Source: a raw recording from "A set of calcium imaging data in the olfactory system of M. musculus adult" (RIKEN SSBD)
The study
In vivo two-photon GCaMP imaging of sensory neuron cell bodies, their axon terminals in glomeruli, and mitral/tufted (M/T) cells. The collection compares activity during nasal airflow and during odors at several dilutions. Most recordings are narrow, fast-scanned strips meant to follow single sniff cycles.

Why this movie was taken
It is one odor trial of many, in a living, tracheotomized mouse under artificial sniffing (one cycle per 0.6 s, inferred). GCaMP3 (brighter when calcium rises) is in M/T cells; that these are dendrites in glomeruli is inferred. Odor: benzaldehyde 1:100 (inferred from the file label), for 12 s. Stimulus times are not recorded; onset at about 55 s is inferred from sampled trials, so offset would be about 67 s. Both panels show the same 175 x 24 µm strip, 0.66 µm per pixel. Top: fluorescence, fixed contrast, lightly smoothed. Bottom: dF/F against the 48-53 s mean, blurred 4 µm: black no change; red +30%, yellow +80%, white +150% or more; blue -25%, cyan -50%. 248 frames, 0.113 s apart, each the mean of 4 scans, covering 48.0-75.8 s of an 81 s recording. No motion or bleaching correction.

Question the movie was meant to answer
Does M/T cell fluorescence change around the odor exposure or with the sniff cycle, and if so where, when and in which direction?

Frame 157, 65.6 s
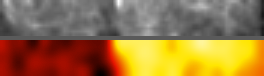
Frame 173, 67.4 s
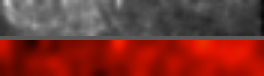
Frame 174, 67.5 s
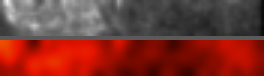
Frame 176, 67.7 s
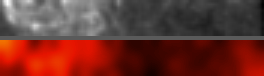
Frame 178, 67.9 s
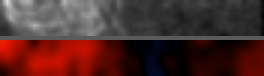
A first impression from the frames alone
The neighbour abandons its own sniff phase during odor and returns to it within about one cycle of offset, with larger pulses. Seen, with the full-rate measurements in the notes: before odor the neighbour crests about 0.2 s after the responder. During odor it pulses in step with the responder. At 67.3 s, when the shared pulse was due, it is at its lowest. It then jumps at 67.5-67.6 s while the responder falls, and repeats at the pre-odor phase. Scattered light cannot produce a rise against the falling responder. Inference: the airflow phase code of one glomerulus may be overwritten or gated off by odor, then released with raised gain. Feed-forward inhibition at the responder's phase or direct odor input could both do this.

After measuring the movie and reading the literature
Odor silences a neighbour's sniff rhythm, then frees it
In four of four recordings of one spot in a mouse's smell centre, an odor that excites one processing unit nearly abolishes the airflow-driven rhythm of the unit beside it, which resumes at almost the old timing within about a second of the odor ending; only one recording shows the neighbour itself beating in step with the excited unit.

First, what went against the claim or could not be run. In-step pulsing of the neighbour itself is clear in only 1 of 4 trials. There is no airflow trace, unaveraged scan, sparse label, other odor or second animal, so cause and generality are untested.

Two adjoining M/T tufts keep different time with the artificial sniff: the left crests about 0.2 s after the right in 4 of 4 trials of one field. Benzaldehyde strongly excites the right tuft. In the raw average the left tuft then seems to pulse with it, and after offset surges while the right one falls, returning to its pre-odor clock within 0.001-0.022 s. So the first reader's observation is there and repeats.

The reading needs narrowing. Early in odor the in-step pulse is about as large in the dark gap and at the edge as in the tuft, and its map hardly resembles the tuft (r 0.08-0.30, against 0.82-0.91 before odor). I separated a uniform haze from a tuft-patterned part, with the pattern taken from the other trials. This part shows the late rhythm in 44/44 pre-odor and 48/48 post-odor cycles, so the method can detect it. In early odor its modulation falls from 5.3-7.3 to 0.3-0.9, and its mean halves. The simplest account is suppression under a haze that beats with the responder. An alternative pattern image leaves somewhat more (0.96-1.50 of 7.5-10.4).

In the main movie the tuft-patterned signal does pulse in step: 14/18 odor cycles, 0/18 at its own phase, growing to 2.35 (CI 1.57-3.03) in the last third, in all five pixel subsets. In the other trials the counts are 4, 8 and 8 of 18, and one keeps its old phase in 9 of 18. Early-phase sister cells, true re-timing or residual structured haze could explain the main trial.

In-plane scatter is unlikely: post-odor neighbour pulses of 11-13 units leave 0.14-0.22 in the responder area. In-plane motion is negligible; axial focus is untested. Averaging four scans blunts pulses but cannot produce the lag or its loss. 'Larger pulses' scale with the higher mean.

Mechanism is open: lateral inhibition with release and lost sensory drive with rebound would look alike. The nearest paper opened, PMC8059884, reports odor-suppressed M/T tufts and discusses both input loss and interglomerular inhibition. What may remain new is the same-phase return after about 12 s of near-silence, in one field. The probable source paper (Iwata et al. 2017, inferred) was not available, so it may already be there.

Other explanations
1. Phase re-timing of the same cells (first reader). For: main, 14/18 cycles in step and 0/18 at own phase. Against: 3/3 other trials lack it late in odor; in FOV1_25 (other2) the residue keeps the OLD phase in 9/18 cycles. As main account 0.15.

2. Sister-cell switch: late-phase cells silenced, early-phase cells of the same glomerulus still driven. Fits main; not separable here. 0.35 for the main movie's in-step part.

3. In-plane scatter of the responder. Against: post-odor neighbour pulses of 10.7-12.6 leave 0.14-0.22 in the responder area (<=2%), while in odor the neighbour carries 12-43% of the responder amplitude; in main it grows while the responder declines. 0.05. Out-of-focus responder tissue below the tuft stays possible for the haze.

4. Residual haze with tuft-like structure leaking into the separated signal, explaining main too. Against: five pixel subsets and local background subtraction (2.82 at 5 deg) agree. 0.25.

5. Sniff pump changed phase. Against: the same clock returns after odor (0.001-0.022 s, 4/4). <0.05; no airflow trace exists.

6. Motion, focus or bleaching. In-plane motion negligible; axial focus untested. 0.04.

7. Suppression and release in the sensory neurons rather than in the bulb: 0.4, vs lateral or centrifugal inhibition 0.5. Not testable here.

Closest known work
- Nearest opened: PMC8059884: MT tuft calcium and glutamate in the same glomeruli; odor suppression in 21% (awake) and 1.8% (anesthetized) of glomerulus-odor pairs for calcium; suppressed calcium very rarely found with excitatory glutamate; authors call this consistent with interglomerular inhibition in a small fraction. Same: odor-suppressed M/T tufts. Differs: in the passages read, no airflow phase before vs after suppression.
- PMC7378796 (opened): putative mitral cells advance spikes 269 to 207 ms with excitatory odors. Differs: excited cells; no offset release in passages read.
- PMC6597857 (opened by passages): artificial inhalation, sparse inhalation-linked suppression; 0.25 Hz.
- PMC3610170 (opened): diffuse M/T signal in anesthetized mice ascribed mainly to EPL lateral dendrites; supports a haze, but chiefly in surface imaging.
- PMC13116878 (opened): airflow-dependent basal glomerular activity, inhibited glomeruli; no sniff-cycle timing.
- PMC4801895 (opened by passages): optogenetic surround inhibition; no odor.
- PMC7335155 (opened by passages): OSN mixture antagonism; background to rival 7.
- PMC6367436 (not opened; abstract): lateral inhibition scarce.
Left as possibly new: same-phase return after about 12 s of near-silence, and one trial of in-step escape.

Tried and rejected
- Raw tuft average as proof of a phase switch: insufficient; gap and edge carry a similar early pulse.
- In-step pulsing as a general rule: rejected, 1 of 4 trials.
- Fixed-fraction in-plane scatter: rejected by reverse-spread control and growing ratio.
- Haze as a fixed fraction of responder light: rejected; rises ~17 at onset, falls little at offset; the post-odor haze term may include blur from the tuft.
- Raised relative gain: not shown; ratio about constant in the separated signal, slightly up in the raw one.
- Pump phase jump, in-plane motion: rejected.
- Not possible here: unaveraged scans, airflow trace, other sniff rates, sparse labelling, other odors or animals, axial focus.
- Display processing: each frame averages 4 scans (0.113 s, 5.3 frames per cycle), which blunts pulses and blurs timing but cannot create a 132 deg lag or its odor-specific loss. Main conclusions use the gray panel, so the dF/F scaling cannot cause them; gamma was inverted; an unknown offset affects amplitude/mean ratios; light smoothing and 8-bit coding add small mixing only near borders. The excerpt ends at 75.8 s, so full recovery is unseen.
- The final two literature searches were refused; novelty is only partly searched.

